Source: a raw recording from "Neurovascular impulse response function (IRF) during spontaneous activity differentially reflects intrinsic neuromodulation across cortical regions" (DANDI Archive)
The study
The authors use widefield imaging of dorsal cortex in awake, head-fixed mice to ask whether the coupling between spontaneous neuronal activity and haemodynamics depends on neuromodulation (norepinephrine or acetylcholine), tracking arousal by pupil, whisking and body movement.

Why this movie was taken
It is one of many resting-state recordings, not chosen for what it shows, and may be uneventful. Female Thy1-jRGECO1a mouse with windows over both hemispheres, anterior up (the picture may be rotated or mirrored); no stimulus. Left: population neuronal calcium (jRGECO1a). Middle: acetylcholine (GRAB-ACh). Right: total haemoglobin (blood volume; dilating vessels brighten). All show the same field as change from each pixel's clip median: brighter is more, darker less. Single cells are not resolved. The clip covers 0-54 s in 181 frames, about 0.3 s apart; in the middle and right panels every other frame is interpolated. Fluorescence was corrected for haemoglobin absorption, but vessel artefacts can remain; motion and bleaching were not corrected. Scale not recorded. Pupil was about 19-28% of eye diameter until 32 s, then larger, peaking at 53% at 48-50 s. Movement was strongest at 12-14 s, and raised at 0-2, 16-20, 32-34 and 44-52 s.

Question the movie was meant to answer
How do calcium, acetylcholine and blood volume vary across the cortex and over time, and how do they relate to each other and to arousal?

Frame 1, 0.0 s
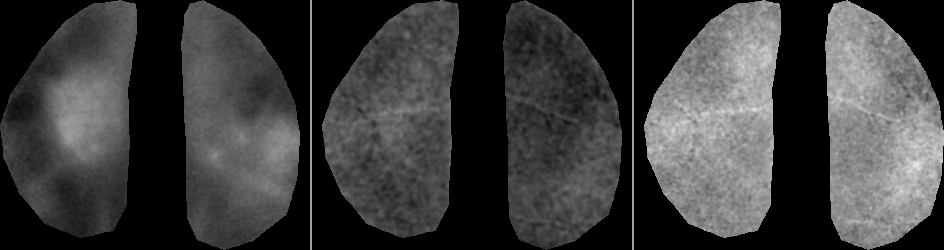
The dorsal cortex couples three processes here. Thy1-positive pyramidal neurons, with their dendrites and axons, supply the jRGECO1a signal, a pooled calcium measure of spiking and synaptic drive. Basal forebrain cholinergic axons release acetylcholine across the sheet, reported by GRAB-ACh. Pial and parenchymal vessels set total haemoglobin. In other work, active neurons, interneurons and astrocytes dilate arterioles about a second or more later, while acetylcholine and norepinephrine, rising with arousal, alter both the firing and the vessels. With no stimulus, the recording asks how far blood volume follows neurons and how far arousal state.

At this moment the mouse is moving slightly with a small pupil, so arousal is probably modest. Neuronal activity is patchy and unequal between hemispheres: one has a broad active central territory, probably somatomotor to parietal, while the other is most active laterally and posteriorly. Acetylcholine looks low and fairly even, slightly lower anteriorly in one hemisphere; the fine lines in the close-up follow vessels and are probably residual artefact, not release. Blood volume is comparatively high across both hemispheres, including the laterally active region. Because vessels lag neurons, this blood probably reflects activity before the clip; one frame cannot establish coupling.

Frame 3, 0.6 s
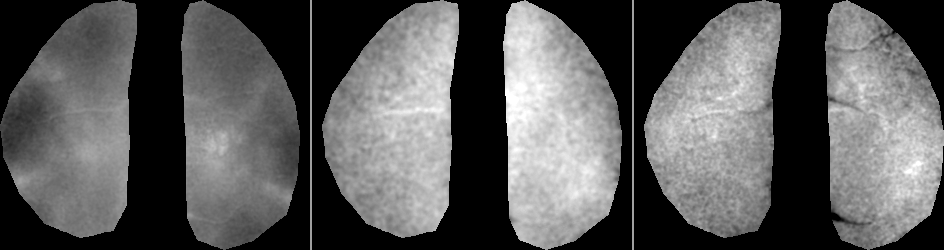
Cholinergic axons appear to release acetylcholine across nearly the whole dorsal cortex during this bout of movement: GRAB-ACh climbs from low to high in both hemispheres within 0.6 s, by 3-5%, most strongly near the midline of the hemisphere that started lower anteriorly. So broad a rise suggests a shared basal forebrain volley, and blood volume changes too little to explain it as residual absorption. The pupil stays small, so this is probably a brief, movement-linked rise rather than strong arousal.

Pyramidal activity reorganises faster. The one-sided central patch and the opposite lateral activity collapse within 0.3 s, leaving both lateral cortices low and weaker, more symmetric activity in medial parietal cortex. By 0.6 s the lateral trough is easing. Acetylcholine may be helping to desynchronise the patchy activity, but their order is unresolved.

Tissue blood volume changes by only about 0.25 µM, as expected if vessels respond slowly. The large vessels reaching the midline, probably veins, darken in one hemisphere more as a brief loss of blood than as the paired light and dark edges of brain displacement. In other mice, large draining veins lose blood at the onset of locomotion, before cortical tissue fills [PMC11931294].

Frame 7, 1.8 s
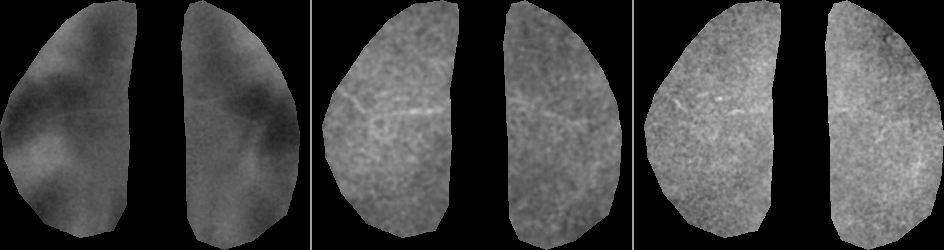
Cholinergic tone is probably falling after a brief volley: GRAB-ACh declines steadily from 0.6 to 1.8 s across both hemispheres, furthest in the one that had peaked near the midline. Acetylcholinesterase clears transmitter quickly, so such a fall fits release slowing or stopping. Movement is known only as a 2 s average, so whether acetylcholine marks only its start cannot be told.

Pyramidal populations return to large, patchy swings. Near-mirror patches, probably somatosensory, become active at 0.9 s; one persists to 1.2 s as its partner fades. By 1.8 s both lateral cortices hold deep low-calcium bands, with a high posterolateral patch in one hemisphere only. Callosal links could align the troughs, and waning acetylcholine may permit these slow fluctuations, though one episode cannot show it.

Blood volume overshoots at 1.2 s, by about 0.7 µM over both hemispheres and furthest over medial central cortex, where neurons had been active 0.6 s earlier, then falls by more than 1 µM by 1.8 s. Early neurovascular filling could explain the medial excess, but the large veins refill within the same 0.6 s, so venous refilling probably carries much of the wider rise.

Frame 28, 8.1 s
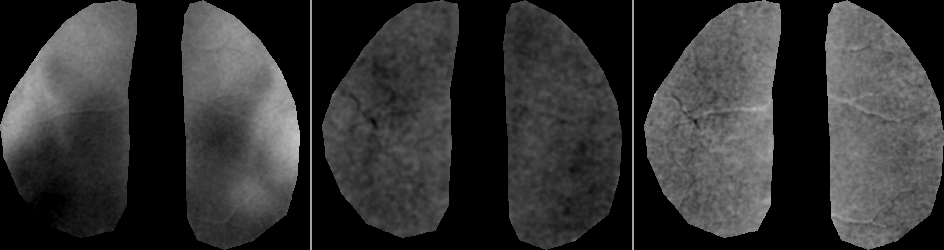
Cholinergic tone rises and falls repeatedly in a fairly quiet mouse. GRAB-ACh is low in both hemispheres at 2.4 s, rises at 3.0 s mainly in one, falls by 4.2-4.8 s, rises in both at 6.0-6.6 s and is low again by 8.1 s. Movement and whisking are only slightly above their usual level, so small twitches or spontaneous basal forebrain fluctuations could drive these swings. Large vessels darken at both rises; at 3.0 s the brain also shifts, whereas at 6.0 s the veins mainly empty, so residual artefact may contribute.

Pyramidal cells fall silent over most of both hemispheres at 2.4 s, and posteromedial cortex again at 4.8 s while one lateral cortex is active. From 5.1 to 6.3 s a medial central population in one hemisphere fires repeatedly, with a weaker partner opposite. By 8.1 s anterior and lateral cortex is active on both sides beside silent posterior cortex, with acetylcholine low.

Blood volume falls by more than 2 µM over both hemispheres between 1.2 and 3.0 s and recovers by 3.6 s, a whole-cortex swing rather than a copy of the calcium patches. At 6.6 s blood then fills the same medial central territory, about 0.9 µM above the rest of cortex and within 1.5 s of its firing onset, as local neurovascular dilation predicts.

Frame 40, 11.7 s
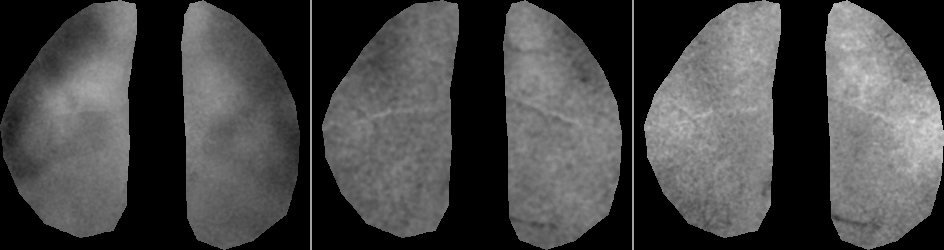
Vessels again follow local neuronal activity. Lateral pyramidal populations, probably somatosensory, switch between firing and silence every 0.3-0.6 s, close to the sampling limit, so their true rhythm is unresolved. Active at 8.1 s in both hemispheres and quiet at 8.7 s, they join a nearly complete silence of anterior and lateral cortex at 10.2 s, then fire strongly 0.3 s later. A rebound from a shared pause, through thalamic or callosal input, is plausible. In one hemisphere the burst is larger and returns at 11.1 s before collapsing by 11.4 s.

Lateral blood rises above the rest of cortex on both sides by 9.0-9.6 s. From 10.8 s it rises again over the hemisphere with the larger burst, about 0.7 µM above the rest by 11.4 s, although calcium there is already low. A lag of about a second fits neurovascular dilation. Blood also rises anteriorly in that hemisphere, so lateral calcium alone may not explain it.

Cholinergic tone recovers partly around 9.6 s but is still low at 11.4 s, after the burst. The apparent climb at 11.7 s is interpolated toward a later sample, so its timing relative to the fall in lateral calcium and to movement is unknown.

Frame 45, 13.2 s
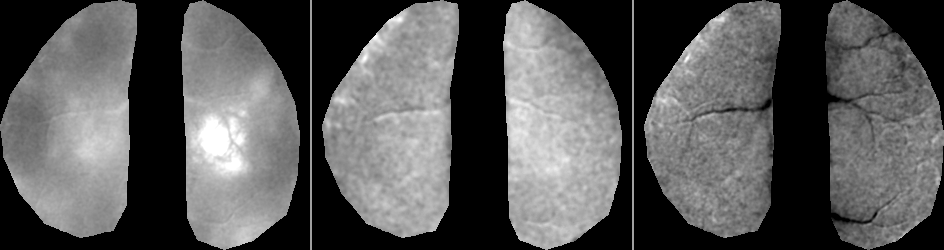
Movement now recruits a focal pyramidal population within a cortex-wide rise. Between 12.9 and 13.2 s, calcium in medial central cortex of one hemisphere, probably limb or trunk somatosensory cortex, jumps from baseline to at least 10%, while the mirror site reaches about 6% and the whole cortex nearly 4%. Both sites had already risen to about 3% at 12.0 s, so this is probably repeated bilateral sensorimotor drive from limb use and returning touch, stronger on one side. The focus contrasts with the broader resting patches; an abnormally synchronous discharge cannot be excluded.

Acetylcholine peaks at 12.0 s, most strongly anteriorly in that hemisphere, eases by 12.6 s, then rises broadly at 13.2 s as calcium does. Both peaks fall in the period of strong movement, suggesting repeated basal forebrain volleys rather than purely local release.

Lateral blood, still rising over one hemisphere at 12.0 s, fades by 12.6 s as its earlier neuronal drive ends. At 13.2 s the brain visibly shifts and the large vessels also darken along their width, so displacement and a brief loss of venous blood probably combine; dilation over the new focus is not yet visible.

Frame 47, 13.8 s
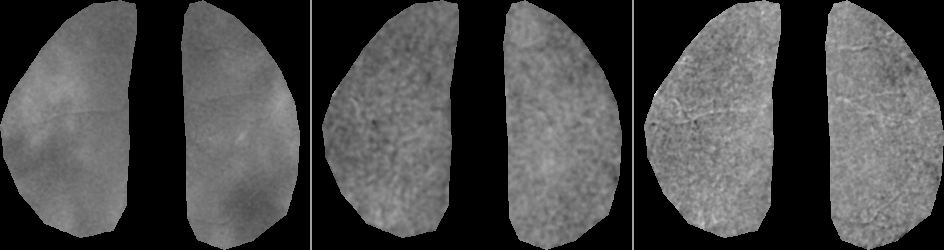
The focal population fired one brief volley rather than holding sustained activity. Its calcium signal falls to less than half by 13.5 s, with only small islands still raised, and is nearly gone by 13.8 s. In Thy1-jRGECO1a neurons the signal can halve in about 0.11-0.18 s [PMC6181368], so firing probably waned over a few tenths of a second after 13.2 s. Movement is known only as a 2 s average, so a brief touch or twitch remains as plausible as a movement-onset input; an abnormally synchronous discharge is not excluded. The weaker mirror activity fades in parallel, and low-calcium patches appear laterally in the opposite hemisphere, then posterolaterally beside the former focus, suggesting a return to regional swings.

Acetylcholine falls by nearly 2% in each hemisphere by 13.8 s, so its rise was also brief, as a short, shared volley would be.

Tissue blood volume recovers evenly and vessel lines reverse from dark to faintly bright, consistent with the brain shifting back and veins refilling. No clear local dilation marks the focus yet, but 0.6 s is probably too early to judge coupling.

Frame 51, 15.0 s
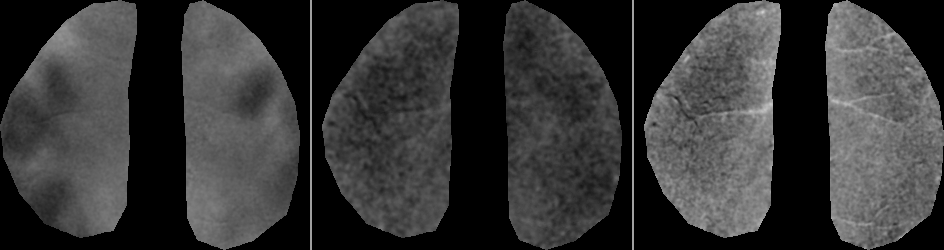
Cholinergic tone drains from the whole dorsal cortex as strong movement ends: GRAB-ACh falls steadily from 13.8 to 15.0 s in both hemispheres, lowest anteriorly and laterally. Release has probably slowed broadly, with sensor unbinding shaping the decline. With movement averaged over 2 s, this rise and fall fits the movement bout about as closely as can be judged, although the pupil stays small.

As acetylcholine drops, pyramidal activity becomes patchier. Lateral populations fall silent in both hemispheres by 14.4 s; the silent territories then deepen, shrink or shift within 0.3-0.6 s, while medial cortex stays even. This repeats the low-acetylcholine, large-swing pairing, but the silent areas are now lateral rather than posterior as at 8.1 s, so acetylcholine does not fix their location.

Large surface vessels brighten against their surroundings over about a second, strongest near the midline on both sides. Refilling or dilation is plausible, though dark edges laterally suggest residual displacement. Anterior tissue blood volume declines. Against that decline, tissue over the 13.2 s focus ends about 0.3-0.4 µM higher relative to the rest of cortex by 15.0 s, with a smaller rise on the other side; a brief volley may therefore have evoked a small local filling, close to the limit of detection.

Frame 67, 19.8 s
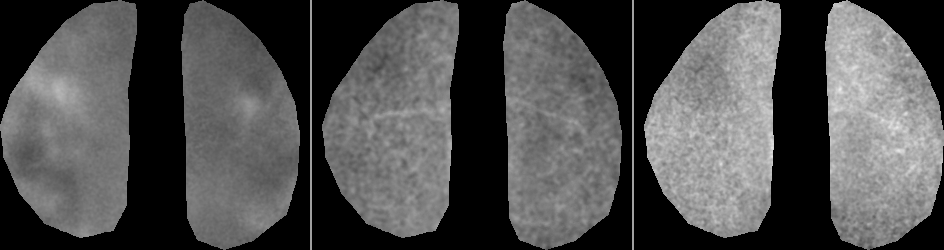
A brief arousal-like event interrupts low cholinergic tone. Posterior cortex falls silent at 15.6 s; at 16.2 s, as movement rises, GRAB-ACh jumps mainly in one hemisphere, medial pyramidal cells become more active, and the large midline veins empty sharply, refilling by 16.8 s. Together these fit a twitch with a basal forebrain volley. In other mice, draining veins lose blood early in locomotion [PMC11931294].

GRAB-ACh then falls to a deep low at 18.6 s although movement stays raised, so movement does not sustain release. At 17.4 s, small mirrored anterolateral populations are active beside a deep lateral silence in one hemisphere. At 18.3-18.6 s the pattern has largely reversed: most central and lateral cortex fires, small medial to lateral islands appear in one hemisphere, and anterolateral areas are silent. Activity largely subsides by 18.9 s, suggesting a brief bilateral wave, probably callosal or thalamic. Calcium is high here while GRAB-ACh is lowest, so the sensor is not simply copying calcium.

Veins and tissue lose blood at 18.0-18.6 s, then tissue rises by nearly 2 µM over both hemispheres by 19.2 s and stays high at 19.8 s. A jump so uniform and fast is more like refilling than local dilation alone; vessel darkening shared with GRAB-ACh shows that residual absorption contributes there.

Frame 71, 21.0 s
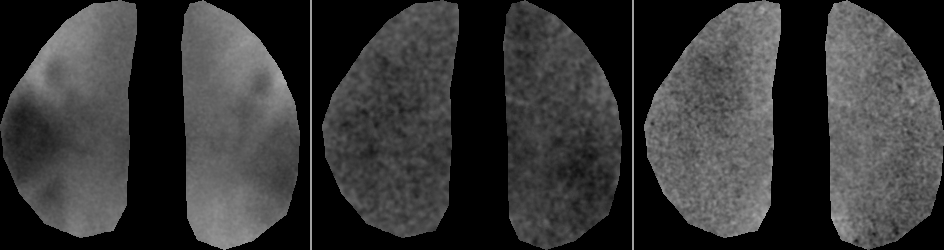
Cholinergic release probably slows across the dorsal cortex as the movement bout ends: GRAB-ACh is raised at 19.8 s, already falling at 20.4 s, and low in both hemispheres at 21.0 s, furthest posterolaterally in one. Blood falls by about 1.4 µM over the same time. Along vessels GRAB-ACh still follows blood, by roughly 0.7% per µM, so overcorrection could account for about half of the 2% decline; slowed release probably accounts for the rest.

Pyramidal activity swings more strongly as acetylcholine falls. A lateral population is already quiet at 20.1 s; the silence appears anterolaterally at 20.4 s, then a broader posterolateral one at 20.7 s. These could be a moving wave or separate pauses in firing. At 20.7 s the opposite lateral cortex is briefly active, but by 21.0 s both lateral cortices are low, unequally, while anterior and posteromedial cortex is raised. Lowered acetylcholine may amplify these swings, but did not start the first.

Tissue blood volume declines broadly rather than over one active territory, so it reads better as a whole-cortex swing than as the fading of local dilation. Transverse vessels are bright in GRAB-ACh and blood until 20.4 s, then fade, as a brief venous filling with imperfect correction would look.

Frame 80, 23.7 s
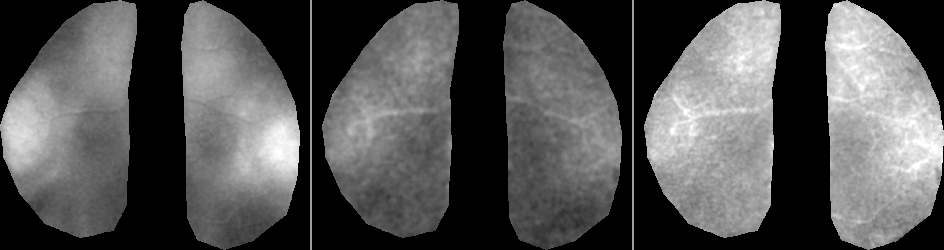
Lateral pyramidal populations, probably somatosensory, fire in a series of brief bilateral bursts while the mouse is quiet, and vessels there fill with them. Posterior cortex is active in both hemispheres at 21.6 s; by 21.9 s both lateral populations fire, then pause by 22.2 s, leaving posterior activity one-sided. Lateral cortex fires again at 22.5 and 23.1 s, and a larger burst peaks at 23.7 s as posterior cortex stays low. Mirrored timing fits callosal or shared thalamic drive.

Blood volume starts rising anteriorly by 22.8 s and is high over both lateral territories by 23.4 s. With bursts at 21.9, 22.5 and 23.1 s, this filling probably sums several responses and no single lag can be read; the 23.7 s burst comes too late to have caused it. Branching vessels brighten with tissue, supporting real dilation, although blood and acetylcholine at 23.7 s are interpolated. The anterior rise has only a weak calcium counterpart.

GRAB-ACh deepens to a trough at 22.2 s, then recovers in a pattern resembling blood volume, vessels included. Some release is plausible without movement, but overcorrected haemoglobin could produce much of this recovery, weakening my readings of earlier parallel rises.

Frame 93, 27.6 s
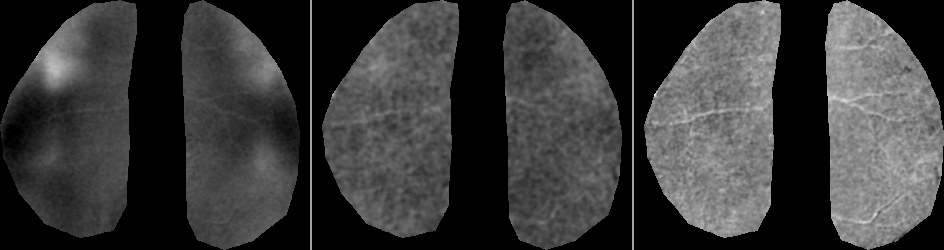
Pyramidal neurons continue to fire in brief bilateral lateral bursts. The 23.7 s burst gives way to deep anterolateral silence by 24.3 s. At 24.6 s one hemisphere is raised laterally while the territory opposite is quiet; 0.3 s later that quiet territory fires as an intense focus, within a renewed bilateral burst, and is back near baseline by 25.2 s. The focus overlaps the 13.2 s volley but lies more laterally and comes with little reported movement, so abnormal synchrony remains possible, as does a small twitch. By 27.6 s small mirrored anterolateral populations are active beside silent lateral cortex, as at 17.4 s.

Lateral blood volume is highest at 24.0 s, where the measurement saturates over one side, then drains. Over the focal territory, however, blood keeps gaining on the rest of cortex, from about 0.7 µM above it at 24.0 s to 1.2 µM at 25.2-25.8 s, and lingers until 26.4 s. This fits local filling after the focus, added to filling from the earlier bursts.

Acetylcholine rises mainly in that hemisphere at 25.8 s while blood is falling, so overcorrection alone does not explain it. Local release is possible, but the large veins empty at that moment, so residual artefact may contribute. Acetylcholine is low again by 27.6 s.

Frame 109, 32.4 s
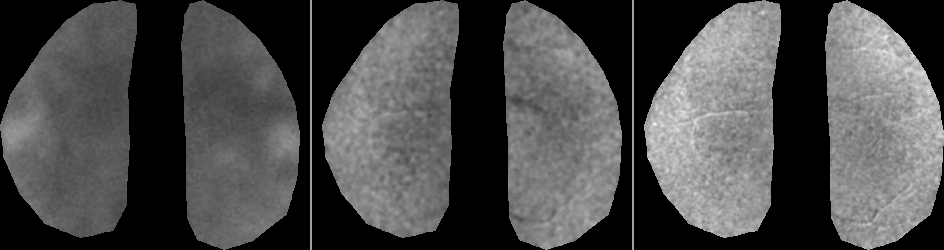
Pyramidal activity moves from large, patchy swings toward a flatter state as cholinergic tone recovers. The small mirrored anterolateral populations alternate with lateral ones: anterolateral active at 27.9 s, both lateral cortices at 28.2 s with anterolateral silence, anterolateral again at 28.5 s, then silence there by 29.1 s. One lateral cortex fires at 29.4 s and its counterpart at 29.7 s; the second persists as a small focus at 30.0 s. By 30.9 s that focus is low inside an arc of active cortex, and the opposite side is active. Activity may have spread outward, but separate bursts are possible. By 32.4 s only weak bilateral lateral activity remains.

Blood volume rises over one anterolateral population around 28.5 s, supporting local coupling; interpolation blurs the delay. Lateral blood rises above the rest of cortex by 29.4-30.0 s on both sides, about a second or more after the 28.2 s burst, and one side stays raised as calcium flattens.

GRAB-ACh is lowest centrally around 29.4 s, rises by 30.0 s and is broadly high by 32.4 s, as movement and pupil enlargement begin. Its lateral pattern resembles blood, so overcorrection may contribute, but the broader late rise exceeds the blood change, making genuine release plausible.

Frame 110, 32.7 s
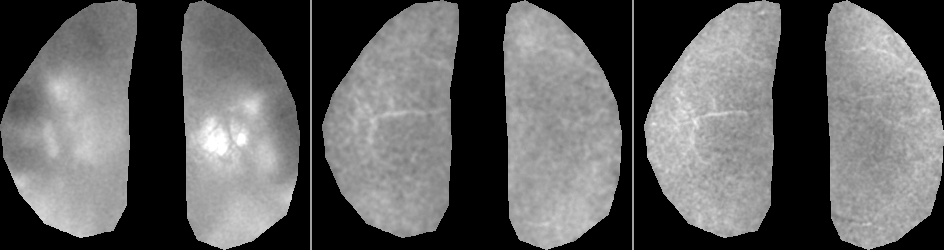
A medial central pyramidal population discharges intensely in one hemisphere as movement begins. Within 0.3 s, calcium climbs from low and even to several closely spaced bright islands averaging about 8%, with about 6% at the mirror site and about 4% over the whole cortex. The islands are probably limb or trunk somatosensory territories; the thin dark lines crossing them are probably overlying vessels blocking light. Posterior activity also rises, while lateral cortex changes little on average and holds a quiet patch in one hemisphere. This resembles the 13.2 s volley and again accompanies movement, so onset-related sensory or motor drive now looks likelier, although abnormal synchrony remains possible.

Acetylcholine and blood at this moment are interpolated between neighbouring samples, so neither can be timed against the discharge. Acetylcholine was already broadly raised just before it, fitting a basal forebrain volley with arousal, and the brightened transverse vessel shows that residual artefact persists. Blood is slightly raised over both hemispheres. Any dilation driven by this burst should come later.

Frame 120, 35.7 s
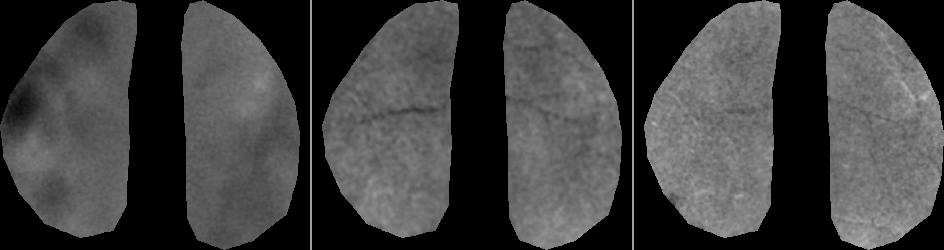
The medial central pyramidal population keeps discharging. After 32.7 s its calcium never returns to baseline but stays near 5%, fires again at 33.9 s with neighbouring lateral patches, falls to about 1% by 34.5 s, surges a third time at 34.8 s, then collapses by 35.4 s. The mirror site follows at 4-6%. Such precise recurrence on both sides suggests a fixed somatomotor circuit, perhaps driven by repeated movement; abnormal synchrony remains possible. By 35.7 s activity is low and one lateral cortex is deeply silent.

Acetylcholine is high at 33.0-33.6 s, remains raised through 34.8 s, then declines steeply, fitting release sustained as long as the discharge while the pupil enlarges.

Large medial vessels and nearby tissue lose blood at 33.6 s and more strongly at 34.8 s, recovering by 35.4 s, while finer lateral branches stay bright. The vessels darken across their whole width, so this is probably venous emptying, as described at the onset of locomotion [PMC11931294]. Against this wide loss, tissue over both foci gains about 0.6-0.7 µM relative to the rest of cortex between 32.4 and 33.6 s. Local filling therefore probably did follow the first volley within about a second, though the uneven venous loss makes its size uncertain.

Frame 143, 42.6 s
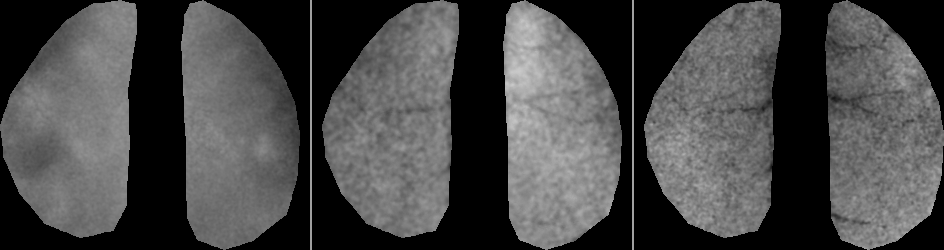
Cholinergic tone swings repeatedly with the pupil larger and movement only mildly raised. GRAB-ACh declines until 37.8 s, recovers in both hemispheres at 38.4-39.0 s, dips at 39.6 s, recovers at 40.2 s in one hemisphere only, and stays low at 40.8-42.0 s before rebounding at 42.6 s, furthest anteromedially in that hemisphere. Blood rises with acetylcholine at 38.4 s, falls with its one-sided recovery at 40.2 s and hardly changes during the final rebound, so incomplete absorption correction cannot make all these swings; spontaneous basal forebrain volleys are plausible.

Pyramidal activity stays patchy. Mirrored anterolateral populations fire beside lateral silence at 37.8 s; at 41.4 s deep anterolateral silence in one hemisphere accompanies an active lateral patch in the other; and at 42.3 s both lateral cortices fire strongly before activity becomes more even at 42.6 s. Pupil enlargement alone evidently does not abolish these swings.

Medial veins and surrounding tissue lose blood sharply at 40.2 s, recover by 40.8 s, then partly empty again at 42.6 s. Each loss coincides with a small rise of medial central calcium on both sides, and a rise of acetylcholine, so a brief twitch or arousal event that empties the veins is plausible; respiratory pressure changes remain possible.

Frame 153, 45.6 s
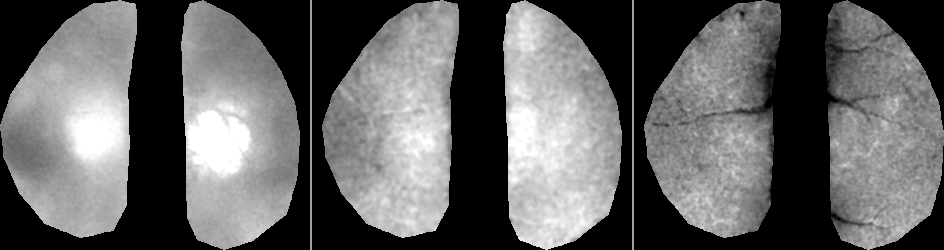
Movement onset recruits the medial central pyramidal population again, now strongly in both hemispheres and for longer. After a low-calcium interval with only lateral-edge activity, calcium jumps by 44.4 s across most of the cortex, to about 6% at the familiar islands and 5% at the mirror site. Neighbouring anterior and lateral populations join by 45.0 s, and by 45.6 s the core has enlarged and the mirror focus has grown to nearly 10%. This sequence suggests callosal recruitment or limb drive becoming bilateral. Movement from 44 s favours sensorimotor drive, but the intensity, repetition and spread keep abnormal synchrony possible.

Acetylcholine is low around 43.8 s, then climbs in both hemispheres to 45.6 s as the pupil enlarges, fitting a broad basal forebrain volley. Its peaks beside both calcium foci could reflect local release or residual blood signal; the anteromedial rise has no matching calcium focus.

Medial veins empty sharply by 44.4 s, the same sample in which the discharge appears, so their order is unresolved; both may follow movement onset, as venous blood loss does at locomotion onset in other mice [PMC11931294]. Tissue blood then recovers broadly, and by 45.6 s it is already about 0.5 µM above the rest of cortex over both foci: focal filling has begun within about 1.2 s of the discharge.

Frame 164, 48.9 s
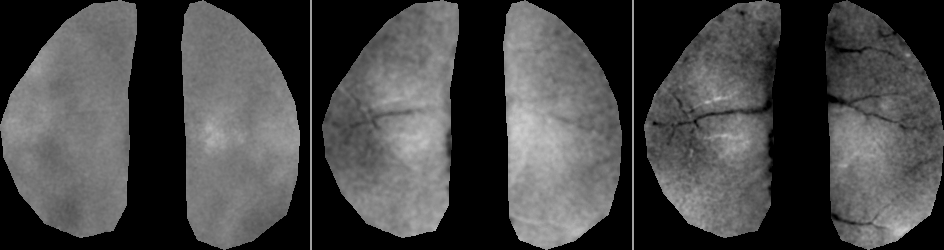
Sustained firing now drives clear functional hyperaemia. Branching vessels, probably arterioles, fill strongly over both medial foci by 46.2 s, and tissue there peaks about 1.4-1.5 µM above the rest of cortex at 47.4 s, some three seconds after the discharge began, before fading. Brief volleys evoked smaller local filling, so the response appears to build with the amount of firing. The large transverse vessels, probably veins, stay dark beside the filling tissue throughout, and anterior and lateral tissue loses blood near peak pupil, fitting venous emptying, noradrenergic constriction or redistribution.

Pyramidal firing ends unequally and in steps. The mirror focus weakens to about 60% of its peak by 46.8 s while the original shrinks to islands. A separate anterolateral population flashes at 47.4 s opposite it, fading by 48.0 s. The islands fire again at 48.3-48.6 s, to about 6% with a weaker mirror response, before falling to about 3% by 48.9 s despite continuing movement.

GRAB-ACh stays high until 47.4 s, then declines. Broad release with arousal is plausible, but its vessel pattern and focal peaks mirror the hyperaemia; judged from the vessels, overcorrection could supply about half of the focal excess.

